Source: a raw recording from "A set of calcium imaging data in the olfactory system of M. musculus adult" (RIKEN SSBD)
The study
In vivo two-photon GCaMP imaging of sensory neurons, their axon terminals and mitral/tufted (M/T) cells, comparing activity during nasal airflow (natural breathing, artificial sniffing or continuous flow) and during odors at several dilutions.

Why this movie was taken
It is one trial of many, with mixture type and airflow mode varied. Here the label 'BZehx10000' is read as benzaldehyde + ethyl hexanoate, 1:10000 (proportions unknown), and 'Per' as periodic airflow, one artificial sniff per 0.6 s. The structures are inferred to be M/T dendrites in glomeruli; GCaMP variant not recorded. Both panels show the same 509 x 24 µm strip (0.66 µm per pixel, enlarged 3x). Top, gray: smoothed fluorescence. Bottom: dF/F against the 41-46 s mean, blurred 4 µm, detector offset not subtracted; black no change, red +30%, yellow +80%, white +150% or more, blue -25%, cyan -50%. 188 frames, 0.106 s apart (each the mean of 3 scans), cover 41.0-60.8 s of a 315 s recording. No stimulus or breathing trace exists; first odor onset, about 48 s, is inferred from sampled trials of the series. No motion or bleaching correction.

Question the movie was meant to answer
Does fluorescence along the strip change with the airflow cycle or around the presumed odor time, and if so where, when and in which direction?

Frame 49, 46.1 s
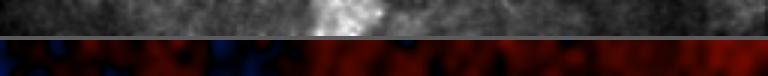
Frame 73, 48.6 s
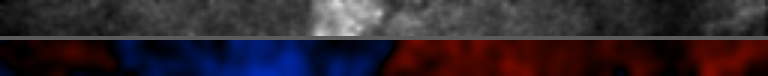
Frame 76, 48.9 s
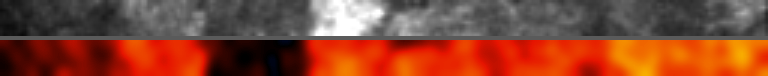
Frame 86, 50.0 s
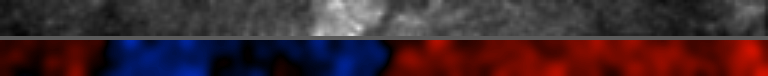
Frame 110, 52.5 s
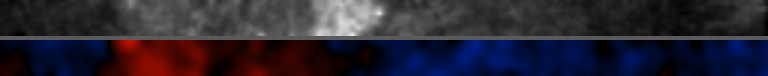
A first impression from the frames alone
Odor-like drive reverses the airflow order: the late flank becomes early. In ordinary airflow cycles the flank follows the bright glomerulus by about 0.1 s. At 48.8 s part of the distal flank is already above its mean while the bright glomerulus and near flank are still slightly low. By 48.9 s the distal flank has the largest fractional rise in the strip (about 50%, patches higher), with a fairly sharp step at the same border seen in the resting neuropil. If airflow phase were a fixed wiring or path delay, the odor should keep the order. Inference: airflow and odor may recruit M/T tufts with separate latencies, set by receptor affinity or epithelial position for odor and by mechanosensitivity or inhibition for airflow. The lead is about one frame, so it is only just resolved.

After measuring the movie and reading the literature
Odor shortens a timing gap, without reversing order
On the first odor sniff, one far patch of the imaged strip of mouse olfactory bulb follows the bright glomerulus by about 20 milliseconds instead of the usual 75 to 90, but it does not overtake it.

The decisive tests could not be run: unaveraged scans, the other five odor presentations and axon-terminal movies are not in the files. What follows rests on one odor onset per movie, in three movies of apparently one strip.

The strip contains territories that follow the artificial sniff at different phases. In plain airflow before odor the bright glomerulus rises first, the distal right patch 86 ms later and the near flank 123 ms later. The first reader saw the distal flank already positive at 48.8 s while the bright glomerulus was negative, and read a reversal.

The pixels are as described. At frame 75 the distal flank is at +8.2 and +4.4%, the bright glomerulus at -4.8% and the near flank at -2.6%; a frame later the distal flank has the largest rise, about 51%, with a step at the resting-brightness border. At the same phase without odor the distal patch sits at -8.1 +/- 1.0%.

The reversal is not there, in 0 of 3 movies. The bright glomerulus falls deeper in each airflow cycle, so it is below its mean while already climbing: it gained 14.0 points between frames 74 and 75, the distal flank 12.5 and 6.8. Their difference at frame 75 is reached in a fifth of airflow frames. By half-rise the bright glomerulus still leads by 17 ms. The distal patch does precede the near flank, but it does so in 23 of 26 airflow sniffs as well. The earliest odor riser is a left territory.

A smaller effect survives. The lag from bright glomerulus to distal patch F1 is 17 ms on the first odor sniff against 51-122 ms in 26 airflow sniffs, and 23 against 27-101 ms in the other periodic movie; under continuous flow it is 10 ms. Subtracting the airflow waveform brings it near zero in this movie, but that value depends on the method.

Against a wider claim: the near flank's lag stays within its airflow range in both movies, and the far end of the distal flank does so in one of two. The second odor sniff is inconclusive: its lag changes sign with the subtraction and is long, 173 ms, even under continuous flow.

Averaging, offset and motion act alike on all territories or are too small. Indicator non-linearity and an odor front arriving mid-sniff remain open. Mechanism was not tested.

The record carries no paper, and the likely source, Iwata and colleagues 2017, was not read. The nearest paper opened, PMC12506969, summarises it as showing airflow oscillations in each glomerulus whose phase odor shifts. The general result is therefore known; the reversal is a product of comparing signs for signals with unequal troughs.

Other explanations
1. Baseline-sign effect (D's deeper trough makes it look late). Explains why D looked later than F: F1-D of 13 is within airflow spread. Does not explain F1 rising where it should fall (step +12.5 against -3.5 +/- 1.4) or the shortened half-rise lag. About 90% as the cause of the apparent reversal; about 20% as the whole story.
2. Response size: larger, saturating indicator transients can change half-rise times, and F has the largest fractional odor rise. Peak-normalised timing removes a threshold effect but not indicator non-linearity, which was not tested. Against: E has a similar subtracted peak to F1 (68 and 66%) yet its lag to D does not shorten clearly. About 25% as a substantial contributor.
3. Odor front arrives partway through the sniff and times the first rise instead of the sniff. FOR: a 10 ms F1-D lag under continuous flow, where no sniff pulse exists. I first counted the second odor sniff in its favour; that fails, because its lag is method-dependent and also long (173 ms) under continuous flow. No valve trace. About 40%, compatible with the best explanation.
4. Motion, display or averaging: shifts of about 0.2 native px; three-scan averaging and the detector offset act alike on all territories' timing. Display clipping of D in gray (up to 29% of pixels) does not touch the color traces. Raw detector clipping is untestable, but would make D look earlier and lengthen the lag. Under 3%.
5. Noise: F1 is about 14 residual SD off its airflow fit at frame 75, D about 3. With one onset per movie, chance for the lag in movie 16 (23 against a minimum of 27 ms) is not negligible. About 10%.

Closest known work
Nearest paper opened: PMC12506969 (in part). Same: states, citing Iwata et al. 2017, that airflow oscillations are glomerulus-specific and that odor shifts their phase. Differs: its own work is airflow discrimination and inhibition. Left as new: only the lag between this one pair of territories on a first odor sniff.
Iwata et al. 2017: no PMC id found, not opened.
PMC12236928 (opened in part). Same: glomerular latency rank is odor-specific (two glomeruli swap rank between methyl valerate and benzaldehyde), and larger responses come earlier. Differs: odor against odor.
PMC7378796 (opened in part). Same: sniff-locked GCaMP signals in M/T cells, citing Iwata. Differs: no airflow-against-odor order in the passages read.
PMC3027679 (opened in part). Same: rat M/T activity under odorized and deodorized artificial flow. Differs: flow-rate effects, electrical recording.
PMC3610170 (opened in part). Same: M/T imaging with sniff-triggered templates. Differs: no airflow-order comparison in the passages read.

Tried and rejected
- dF/F from the gray panel: display offset inflates dim areas (about 30% against about 10% in color), so color was decoded.
- First-harmonic phase alone: F1-D 55-71 ms; replaced by half-rise.
- Sign against mean as an onset test: F1 above and D below mean occurs in 24 of 163 airflow frames in this movie, though in none of the 20 at the matching phase.
- My own first statements that the lag falls to about 0 and returns on the next odor sniff: the same-estimator test gives about 20 ms, and the second sniff is inconclusive.
- Motion: first attempt failed on a software argument, repeated successfully.

